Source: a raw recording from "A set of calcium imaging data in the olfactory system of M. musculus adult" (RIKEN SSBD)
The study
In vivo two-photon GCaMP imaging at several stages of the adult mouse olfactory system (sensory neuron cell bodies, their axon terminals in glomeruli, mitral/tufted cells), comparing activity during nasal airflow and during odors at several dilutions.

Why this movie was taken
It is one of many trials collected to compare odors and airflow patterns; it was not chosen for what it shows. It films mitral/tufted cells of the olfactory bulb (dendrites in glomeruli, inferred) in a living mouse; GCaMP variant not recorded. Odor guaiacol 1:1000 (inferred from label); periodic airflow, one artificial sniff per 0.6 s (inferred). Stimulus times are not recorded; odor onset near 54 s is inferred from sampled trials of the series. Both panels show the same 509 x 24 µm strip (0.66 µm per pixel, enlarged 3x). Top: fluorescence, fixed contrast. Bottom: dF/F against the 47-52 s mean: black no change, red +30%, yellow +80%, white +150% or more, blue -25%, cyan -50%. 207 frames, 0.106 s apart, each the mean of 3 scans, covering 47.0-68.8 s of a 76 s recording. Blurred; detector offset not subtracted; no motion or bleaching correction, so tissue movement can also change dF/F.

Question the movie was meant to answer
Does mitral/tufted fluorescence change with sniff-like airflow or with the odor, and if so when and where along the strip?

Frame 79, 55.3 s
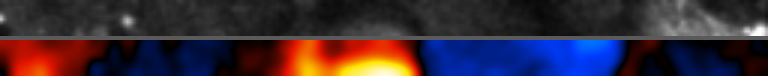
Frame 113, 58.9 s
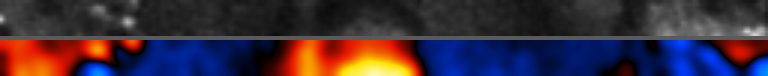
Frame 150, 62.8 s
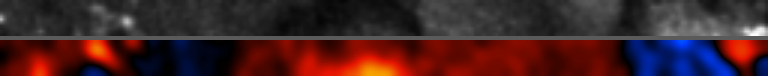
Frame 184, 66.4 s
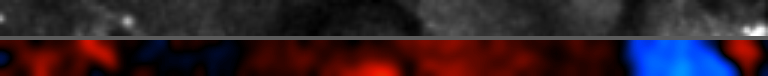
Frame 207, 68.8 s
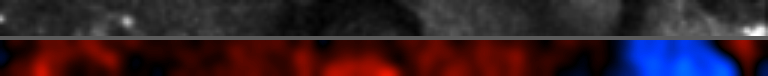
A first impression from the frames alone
Two glomeruli recruited together separate at offset: one collapses within a sniff, the other keeps enlarged airflow pulses for at least 8 s. Seen: both territories jump within about one frame near 54.7 s. Near 60.6 s the dome collapses, while the recruited end still pulses strongly at 61.3-62.6 s and remains clearly raised on early sniff phases to 68.2 s. Notes report that these pulses stay three to four times the pre-odor size and recur in a second pulsed trial but not under continuous airflow. Inference: the end may receive higher-affinity guaiacol input, so residue re-sampled by each sniff is above its threshold but mostly below the dome's. Alternatively, recent odor may leave its sensory axons or tufts more responsive to mechanical airflow, a short-term sensitization. The plateau favors sensitization or a slowly desorbing reservoir in the mucosa over simple wash-out.

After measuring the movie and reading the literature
Smell ends, one glomerulus still pulses with sniffs
In both trials with guaiacol and sniff-like airflow, one mouse olfactory-bulb glomerulus kept answering each air pulse about four times more strongly than before for 8 s after the smell ended, while a neighbour largely switched off; the cause is untested, and lingering odor is the leading guess.

Not testable here: odor at the nose, glomerular thresholds, a no-odor trial of equal length, and receptor-axon activity. The cause therefore remains inference, and everything below concerns one pair of glomeruli in what appears to be one field.

Seen: guaiacol recruits both glomeruli at about 54.7 s. After odor ends near 60.5 s, the left-end glomerulus keeps sniff-locked calcium pulses 3.6-4.6 times their pre-odor size to the end of the excerpt, in 2 of 2 periodic trials. Airflow pulses in mid neuropil stay constant and drift is under half a pixel, so movement or stronger airflow is unlikely. Under continuous airflow (0 of 2) the end does not pulse and sinks below baseline.

The contrast with the dome is narrower than first written. The dome drops to 20-25% of its odor signal in about a second, then decays over 8 s, almost identically in both airflow modes. Its own small pulses also exceed their pre-odor size, by 1.9-4.4 times. Only relative to odor-period pulses do they separate: the end keeps 28-37%, the dome 7-12%. Averaged over time the end is the lower, because its troughs fall below baseline. A late plateau appears in trial 63 and a dip with regrowth in trial 64.

What drives the end? Its late pulses share the odor period's phase within about 3 ms in both trials and hold it as amplitude changes. Before odor, pixels within this glomerulus differed in phase by 76-88 ms; late, as during odor, they are nearly synchronous. Uniform amplification of the pre-odor signal would not do that, so continuing odor input is favored, at about 50%. Against it, the pre-odor signal is a mixture, so amplification of one hidden component could look the same. The map comparison, once corrected for noise, is not decisive (late-odor 0.80 and 0.80, late-pre 0.69 and 0.75). Simple wash-out predicts neither plateau nor regrowth, and continuous airflow shows no lingering excitation. Sensitization (about 22%) and a circuit after-effect (about 20%) remain open.

Acetophenone also leaves large pulses in the same glomerulus (2 of 2), with a map matching odor at r 0.96-0.97 but about 0.2 s shifted in sniff phase. Airflow gain cannot explain that; odor acting at another sniff phase, or an offset response, might.

The nearest paper opened, PMC13066794, reports lasting but inverted post-odor patterns. Sniff-locked, odor-phase pulses that need pulsed airflow were not found there. The probable source paper could not be read, and may plot these very trials.

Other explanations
(a) Short-term sensitization of the airflow (mechanosensory) response: about 22%. For: needs pulsed airflow (0 of 2 continuous trials); flat or regrowing amplitude; after correction the late map still resembles the pre-odor map (0.69, 0.75). Against: late pulses take odor-period phase and lose the pre-odor phase spread, unless only one hidden component is amplified. After acetophenone the same glomerulus pulses 0.2 s off both pre-odor and odor phase with a map matching odor (r 0.96-0.97) in 2 of 2 trials, so gain on the airflow response cannot be a general account of post-odor pulses here.

(b) Circuit after-effect (rebound, disinhibition, altered local gain): about 20%. For: dense neuropil falls 34-48% after odor and the end's troughs sink below baseline; post-odor bulb states are published (PMC13066794). Against: those are anticorrelated with the odor pattern, whereas this map correlates positively with it.

(c) Slow calcium or indicator decay: under 5% for the end (pulses do not decay after 63 s; absent in continuous flow). Likely for the dome's tail, nearly the same in both airflow modes.

(d) Movement, focus, scattered light or stronger airflow: under 5% for the growth in amplitude (small drift, constant mid-neuropil pulses, repeats).

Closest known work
Nearest opened: PMC13066794 (in part). Mouse bulb glomeruli and locust antennal lobe keep odor-specific activity after offset, in mouse up to about a minute. Same: odor history outlasts the odor. Differs: those OFF patterns are inverted relative to odor. Left as new, if not in the unread source: enlarged, sniff-locked post-odor pulses in one glomerulus, present with pulsed (2 of 2) and absent with continuous airflow (0 of 2).
PMC13116878 (opened in part): basal glomerular activity depends on nasal airflow; cites Iwata 2017 for airflow responses in about 50% of glomeruli at receptor axons and 80% at mitral dendrites. No post-odor change in the passages read.
PMC3578271 (opened in part): juxtaglomerular cells with transient OFF responses; not 8 s of sniff-locked pulses.
PMC10957668 (opened, search words not found): nothing relevant found.
Abstracts only: PMC4585128 and PMC5719977 (habituation, history-dependent mitral responses to later odor); PMC6826284 and PMC3027679 (odor deposition in the nose; nasal flow and bulb responses).

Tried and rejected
Drift carrying the pulsing spot at x 90-108 into the ROI: rejected (shift at most about 0.45 px; core excludes it). Wide end ROI (x 5-110) for maps: dropped because that spot dominates the pre-odor map (pre/post r 0.72-0.82, odor/post 0.11-0.28, against my reading). Map comparison as decisive evidence: withdrawn after reliability correction. 'Larger pulses are simply earlier': not supported within the post-odor range (constant phase). Regrowth as a repeatable feature: withdrawn, 1 of 2 trials. Stronger airflow: rejected (mid neuropil constant).
Could display processing create it? Each frame is the mean of 3 scans, giving about 5.7 samples per sniff, so single-cycle peaks jitter; fits pooling 3 or more cycles avoid this. Gray gamma was inverted; smoothing and the unsubtracted offset distort absolute dF/F but affect pre and post alike, so within-ROI growth is not produced by them. The excerpt stops at 68.8 s, so the end of the effect is unseen.

